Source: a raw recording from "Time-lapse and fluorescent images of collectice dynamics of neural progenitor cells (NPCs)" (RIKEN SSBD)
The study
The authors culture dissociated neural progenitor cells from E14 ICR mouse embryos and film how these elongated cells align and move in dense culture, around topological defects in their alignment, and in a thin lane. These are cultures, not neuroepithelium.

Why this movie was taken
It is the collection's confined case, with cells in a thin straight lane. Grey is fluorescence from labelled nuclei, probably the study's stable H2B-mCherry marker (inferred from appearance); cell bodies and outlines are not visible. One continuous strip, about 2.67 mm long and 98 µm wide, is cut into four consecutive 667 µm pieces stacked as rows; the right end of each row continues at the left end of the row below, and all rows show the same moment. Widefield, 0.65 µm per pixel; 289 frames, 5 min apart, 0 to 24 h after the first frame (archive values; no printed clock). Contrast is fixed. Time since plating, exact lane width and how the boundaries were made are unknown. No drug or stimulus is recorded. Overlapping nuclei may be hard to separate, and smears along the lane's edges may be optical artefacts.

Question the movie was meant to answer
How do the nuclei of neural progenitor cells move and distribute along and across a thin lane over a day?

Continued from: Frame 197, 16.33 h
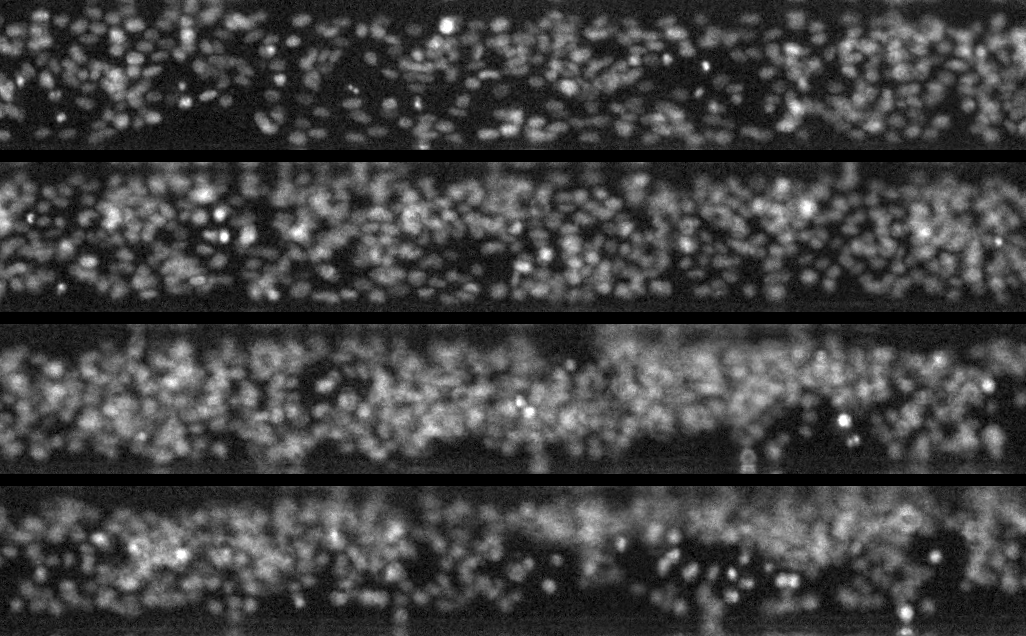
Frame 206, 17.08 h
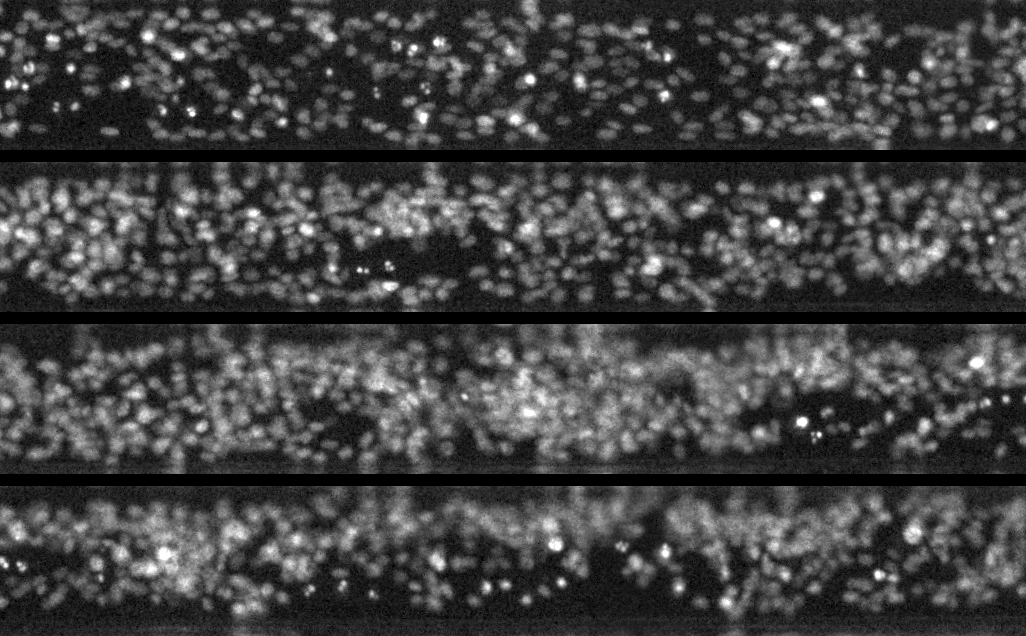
The progenitors' third-piece mass swings back across the lane and probably partway along it. Cells fill most of the bare wall margin by about 16.8 h, and the small hole closes within about 10 minutes of 16.33 h, but a new opening appears farther along by 17 h. A bright, probably dead body in the vacancy beyond the mass moves about 25–30 µm toward the strip's start. The bodies that moved the other way by 16.33 h lay inside the mass, so displacement differs from place to place, and a dead body cannot stand in for the paths of living cells. Cells at the mass's far end also leave a longer vacancy, which continues into the fourth piece and is crossed by a loose, oblique string.

In the second piece, a sparse patch becomes an enclosed hole about 80 µm long, with cells still lining both walls, so the looser population also parts lengthwise. In the fourth piece, cells cross the former vacancy while a notch cuts nearly through the wall band just before it, suggesting tension and re-spreading side by side. Softer focus at 16.58 h prevents judging piling then.

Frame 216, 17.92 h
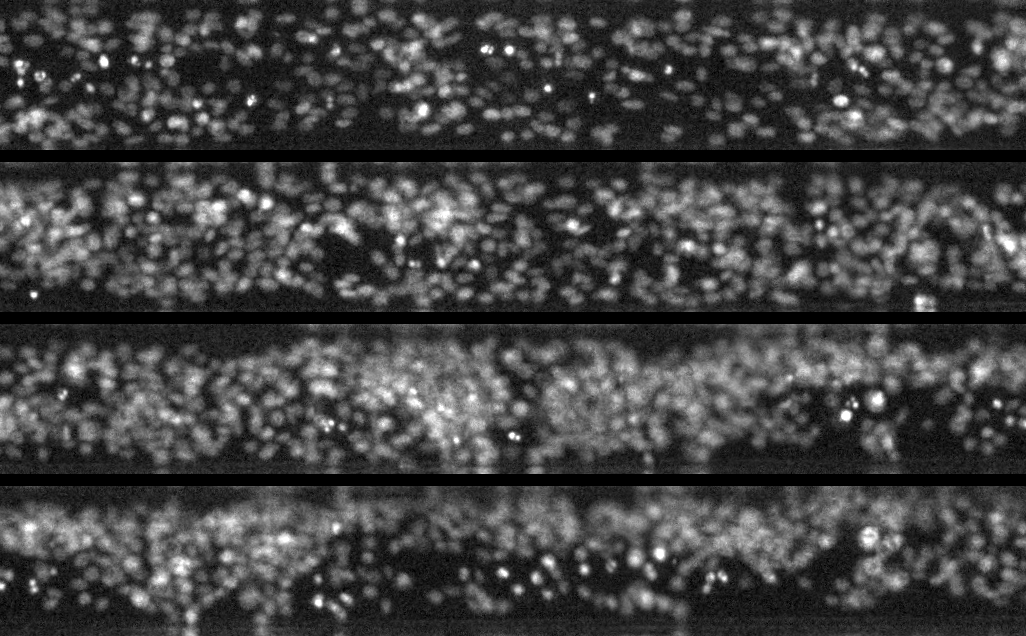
The progenitors' third-piece mass repairs one opening and then tears elsewhere. After 17.08 h cells crowd into a dense oblique ridge beside the hole midway along, and they largely fill the hole by 17.75 h. Within the next 10 minutes a cleft roughly 20 µm wide opens ahead of the packed cells and nearly crosses the lane. Slow filling and abrupt parting again fit crawling repair against contacts failing under tension, though the two sides migrating apart remains possible.

Beyond the mass, the bright, probably dead body barely moves until 17.5 h, then shifts about 30 µm toward the strip's end, undoing its earlier displacement. The loose oblique string there is gone, replaced by small clumps.

In the second piece, cells refill the long hole but leave a smaller one nearer the strip's start. In the fourth, the wall band closes its notch, while isolated nuclei persist opposite and a new bay opens farther along. Focus softens at 17.33 and 17.67 h, so layering cannot be judged then.

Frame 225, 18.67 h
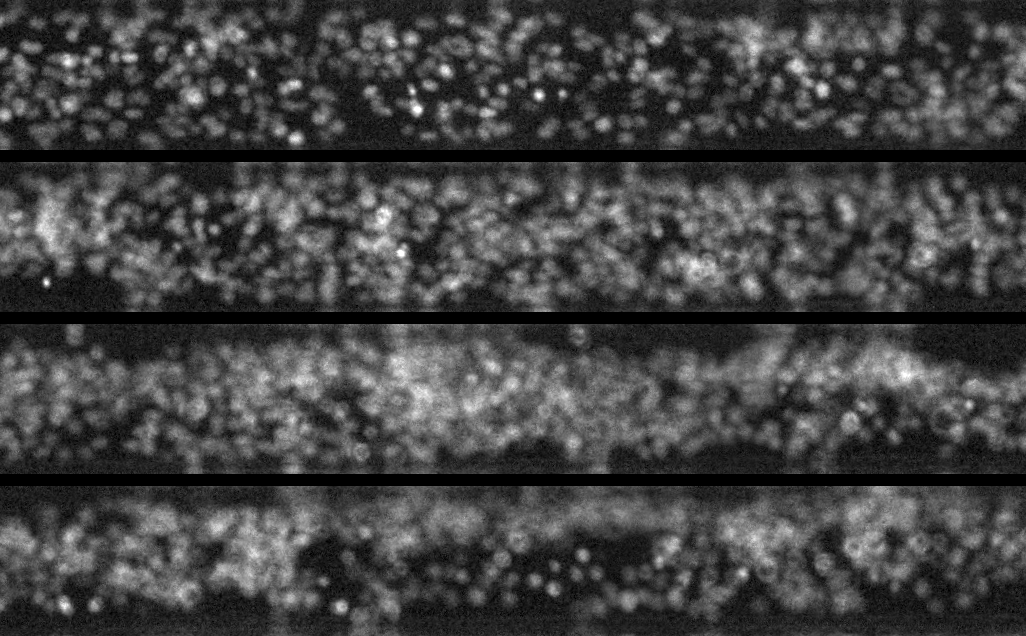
The progenitors' third-piece mass seals its cleft quickly while opening other weak spots. Cells mostly bridge the cleft by 18.17 h, about 15–25 minutes after it opened, so my earlier contrast between abrupt parting and slow crawling repair does not hold for narrow clefts. A smaller hole, roughly 30 µm across, then opens behind the packed ridge by 18.42–18.5 h and only partly fills.

Farther along, cells pull off the wall they had crowded from about 18.42 h. By 18.67 h they have largely filled the vacancy opposite, leaving shallow bays at both walls. The bright, probably dead body there moves only about 10 µm as cells gather around it, which fits local movement across the lane better than carriage of the whole group along it.

In the fourth piece, cells fill the recent bay, but the first mass compacts and leaves a gap behind its rounded edge. A vacancy in the looser first-piece population opens and refills within half an hour. Soft focus at 18.17 and 18.67 h prevents judging piling.

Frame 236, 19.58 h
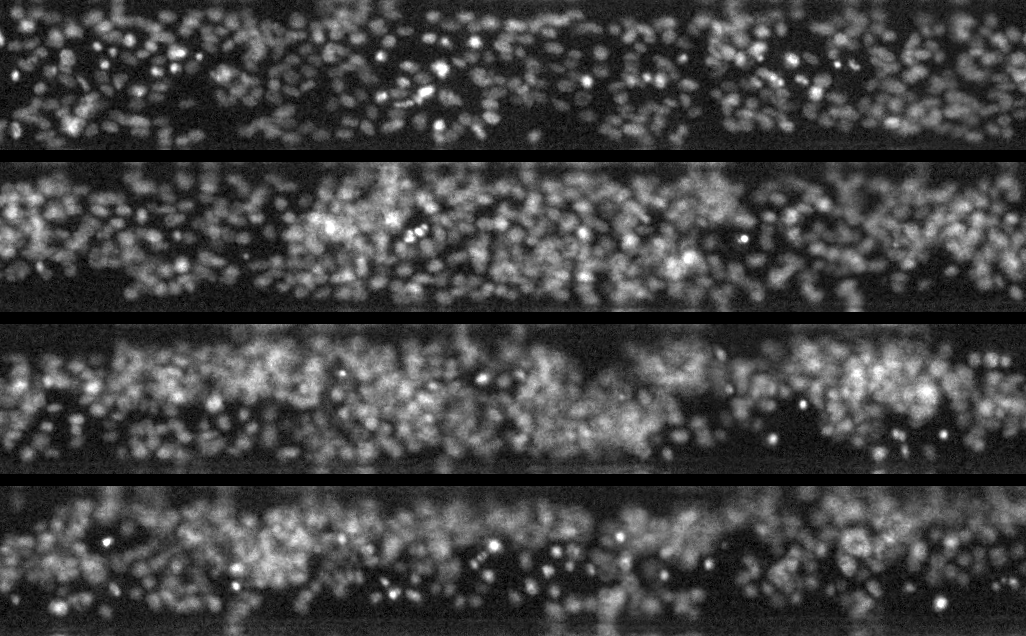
The progenitors now draw together in the second piece, so even the looser population condenses. From about 19 h cells gather into a crowd roughly 290 µm long by 19.58 h, and the ground thins at both ends. Local traffic toward the crowd, probably helped by adhesion, explains this better than division. Early on, a small hole opened inside and mostly filled within about 10 minutes. Beside the crowded part, a compact bright body becomes several fragments between 19.25 and 19.58 h, probably an apoptotic nucleus breaking up, since equally sharp focus at 19.17 h did not show them.

In the third piece, neighbouring stretches again shift to opposite walls. Cells near the start crowd one wall, while those past the middle pack against the other in a rounded edge, leaving a notch about halfway across the lane and sparse ground beyond. Cohesion with sideways contraction or migration could both do this.

In the fourth piece, cells refill the gap behind the first mass, but a new notch interrupts the wall band by 19.58 h.

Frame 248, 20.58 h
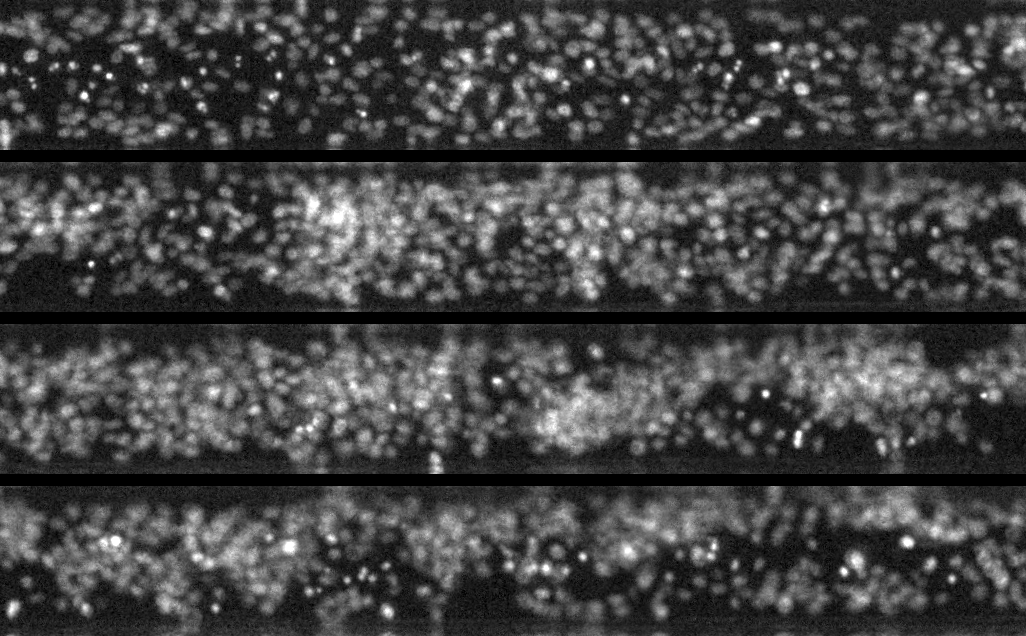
The progenitors loosen their crowds into more even layers while a compact clump pulls away in the third piece. Near that piece's start, cells leave their preferred wall and fill the sparse ground opposite, so by 20.58 h mostly distinguishable nuclei span the lane. Past the middle, cells part around 19.92 h and a cleft nearly crosses the lane by 20.08 h. Cells then arch along one wall and reduce the older notch to a shallow bay by 20.42 h, while the detached group rounds into a dense oval at the opposite wall. Cohesion probably holds this group together as outer cells migrate around it, though focus changes make its layering uncertain.

In the second piece, the crowd spreads beyond a denser end, so its condensation was temporary. Its bright fragments are no longer recognizable at 19.75 h; engulfment, detachment or leaving focus could explain this.

In the fourth piece, cells close the band's notch within about 10 minutes, but by 20.58 h the band is uneven again, with bays between clumps and a longer vacancy farther along.

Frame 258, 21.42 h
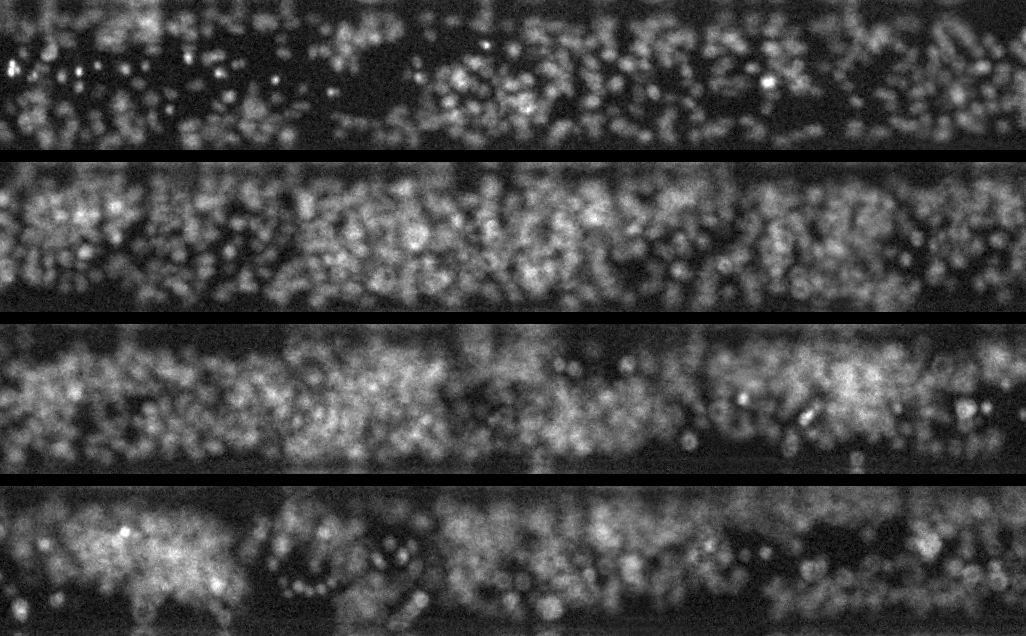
The progenitors now open their looser population in the first piece, while the detached clump in the third is reabsorbed. In the first piece, cells leave the mid-lane from about 20.83 h, lining both walls and crowding the far side of a gap roughly 50 µm wide. Bright, probably dead bodies stay scattered in the emptied middle, so living cells are likely crawling away rather than everything being swept along.

In the third piece, a hole about 50 µm across opens between the main mass and the oval clump by 21.17 h, and cells partly refill it by 21.42 h. The oval broadens back into its neighbours, so its compaction was temporary.

In the fourth piece, the first mass tightens and its trailing edge draws back about 40 µm, leaving a cleft, as contractile cohesion would predict. The band beyond spreads across the lane instead; farther on, cells along both walls border a long vacancy. Softer focus at 21.25–21.42 h prevents judging piling.

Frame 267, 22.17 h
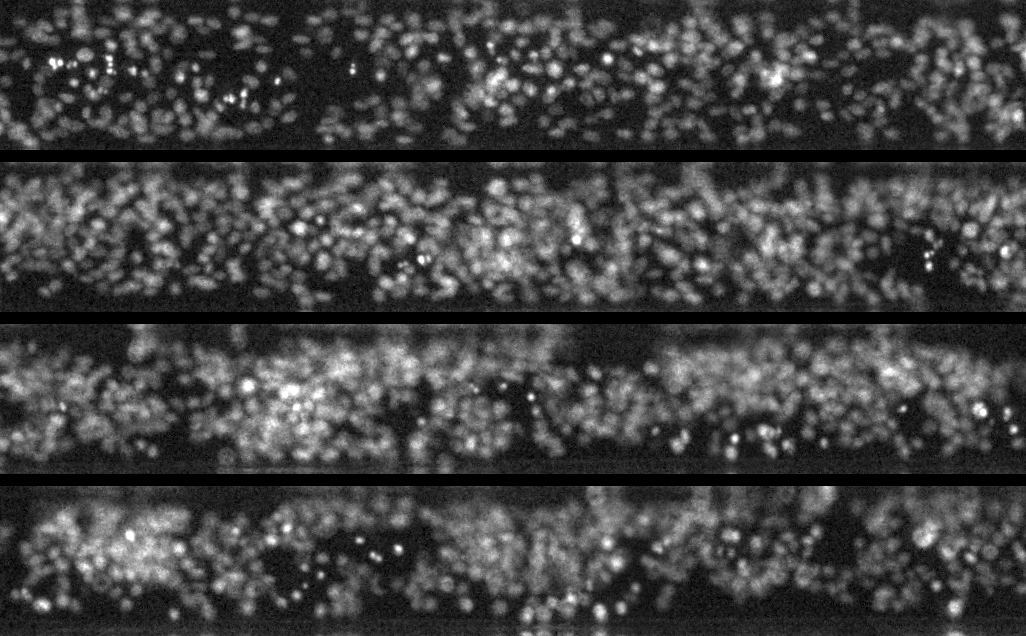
The progenitors bridge their largest vacancies while smaller weak spots open. In the first piece, cells repopulate much of the emptied mid-lane, leaving a smaller gap. Some bright, probably dead bodies near the strip's start shift roughly 15–25 µm toward its end while others barely move, so some displacement by moving neighbours is plausible.

In the fourth piece, cells cross the long vacancy by about 21.8 h and reduce it to a short gap, while the first mass loosens into its neighbours and closes its cleft. Traction seems to prevail there for now.

Near the second piece's end, cells part within about 10–15 minutes into a hole some 50 µm across, which holds bright bodies and persists. In the third piece, the hole beyond the main mass is down to roughly 30 µm at 21.5 h but widens again within minutes. Cells then divide it into pockets, with a new bay beyond at one wall; farther on, the wall band lengthens, leaving bright bodies along the opposite margin.

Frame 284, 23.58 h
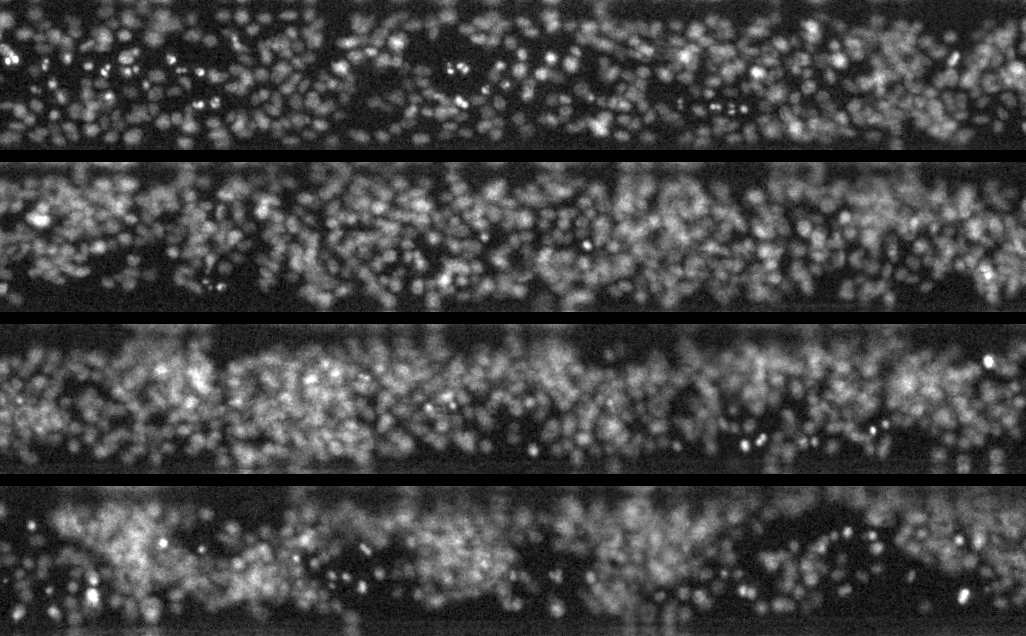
The progenitors again do opposite things in neighbouring stretches: they knit the third piece together while the fourth breaks into clumps. In the third piece, cells keep the hole and wall notch beyond the main mass open until about 23.08 h, then reduce the hole to small pockets by 23.58 h and the notch to a shallow bay, giving a more continuous layer. By 23.58 h a narrow cleft cuts in at one wall, so this layer may part again.

In the fourth piece, the middle mass begins dividing by 23.08 h, and its halves stand roughly 40 µm apart by 23.58 h. Farther on, cells thin out and reopen much of the vacancy they had bridged, leaving a wall strand and isolated nuclei. Tension drawing cells toward several adhesive centres would do this, though migration alone could.

In the first piece, cells refill ground near the strip's start while gaps persist farther along. In the second, they close the hole near its end by 22.67 h, but a wall bay opens near its start. From late in the third piece onward, cells have crowded the same wall for most of the day, so that preference is lasting. The opposing wall streams, in contrast, have faded to a weak drift toward the strip's start at that wall. Softer focus near 23.08 h prevents judging piling then.

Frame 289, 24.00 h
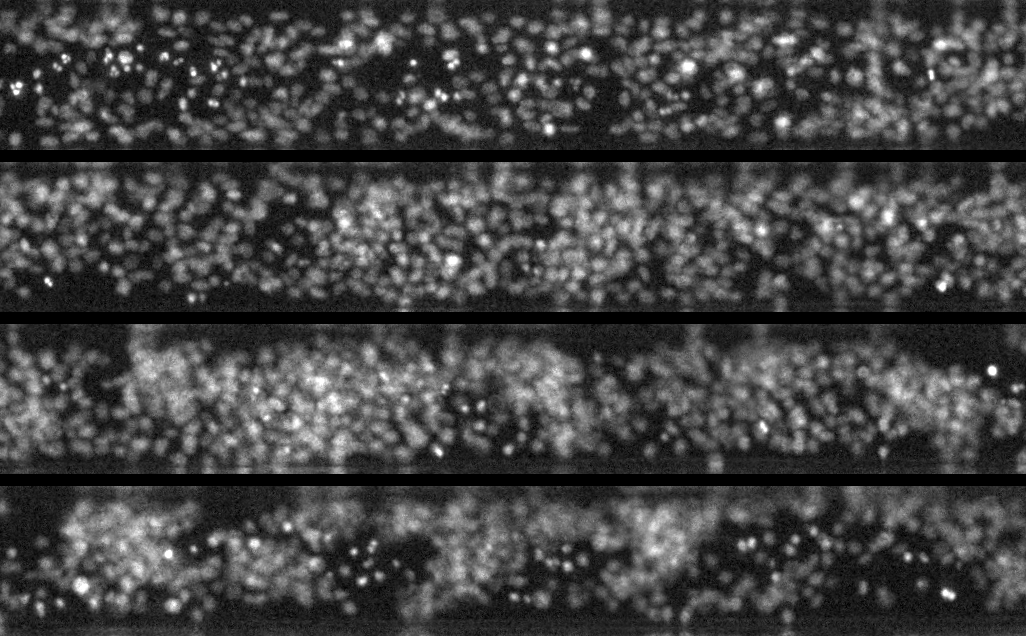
The progenitors end the movie still exchanging cohesion for spreading, with no stable layer and only weak remnants of the streams that ran along the walls early on. In the third piece, cells close the narrow wall cleft by 23.67 h, so the parting I suggested there does not follow. A different opening, roughly 25 µm wide, is clear nearer that piece's start by 23.92 h. Farther along, cells spread into the wall margin that held mostly bright, probably dead bodies, while the mass just before it bends across the lane and leaves a notch at the opposite wall.

In the fourth piece, the two middle masses are joined by a band along one wall, with isolated nuclei left beneath it. The first mass rounds up and separates from its neighbours, consistent with contractile cohesion. In the second piece, cells near the start loosen and partly refill their wall bay, but a small hole opens beyond.

Division is too slow to explain these swings; local migration and adhesion probably drive them. Nuclei alone cannot show tension. Softer focus at 23.92 h prevents judging piling then.

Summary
Neural progenitors in this lane begin as opposing streams and end as a crowded, constantly remodelled population. For the first 6–8 h, cells at one wall move mainly toward the strip's start and cells at the other toward its end, at roughly 1.2–1.6 µm/min, while mid-lane cells pass in both directions. By 8–10 h the stream toward the end has largely lost its direction; the other weakens more slowly. In related cultures these cells also move both ways along their alignment, reverse every one to two hours and slow with time, probably from phototoxicity [PMC11923915]; crowding is another explanation here. Total nuclear signal rises about 1.5-fold, so division or inflow probably raises density, although marker brightness could contribute.

Meanwhile compact masses form beside vacant ground in the second half and never settle. The fourth-piece band lengthened by 10.6 h, sent lobes across the lane by 11.8 h and lost most of them by 12.7 h. The third-piece mass opened a hole about 120 µm long by 14.1 h, closed it by 15.58 h and parted again by 16.33 h. Crawling probably competes with adhesion and contractility, but nuclei show neither force nor contact.

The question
Along the lane, nuclei do not even out: density differences between 100 µm stretches grow over the first 8–10 h and then persist (compare 0, 9.92 and 24 h). Movement is mainly lengthwise and bidirectional, sorted by wall early on. Streams in the second piece run toward the strip's end along both walls at about 4–8 h, which helps explain its thinning start and crowded end.

Across the lane, cells in the first half initially line both walls with a sparser centre. From late in the third piece to the end of the strip, they crowd one wall for most of the day, while a stretch just before switches walls, as at 9.6 h. Isolated nuclei lie mostly along the lane, less so after about 18 h.

Long paths of individual nuclei remain unresolved in the crowds, so reversal times cannot be given.

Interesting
1. *Opposing wall streams.* As displayed, both keep their wall on the right, except at one wall of the second piece from about 3 to 12 h. Intrinsic handedness, or chance sorting of cells that follow neighbours, could explain this. I am confident of the early streams, not of the cause. Replicate lanes with known image orientation, and actomyosin inhibition, would test it.

2. *Repeated parting and repair.* Holes opened and closed at changing sites, as at 14.1–15.58 h and 17.75–18.17 h. Contacts may fail under tension, or groups may stream apart; the dense unconfined culture shows no comparable large gaps by eye. In epithelial models, alignment defects concentrate stress and can start holes [PMC13469578]. Imaging membranes and N-cadherin, cutting strands by laser and inhibiting myosin would separate these explanations.

3. *A lasting one-sided band.* Local substrate, wall shape or tilt could bias cells, or cohesion could maintain the band. The preference is clear, but one lane cannot identify the cause. Rotating the chamber, mapping the coating and comparing replicate lanes would test it.

4. *Bright bodies.* Compact, often fragmented bodies become more numerous late and stand out in vacancies. Over the whole movie, however, their surroundings are only slightly sparser than average in the second half and not in the first, so a link between death and gaps is weak. A live caspase reporter would test it.

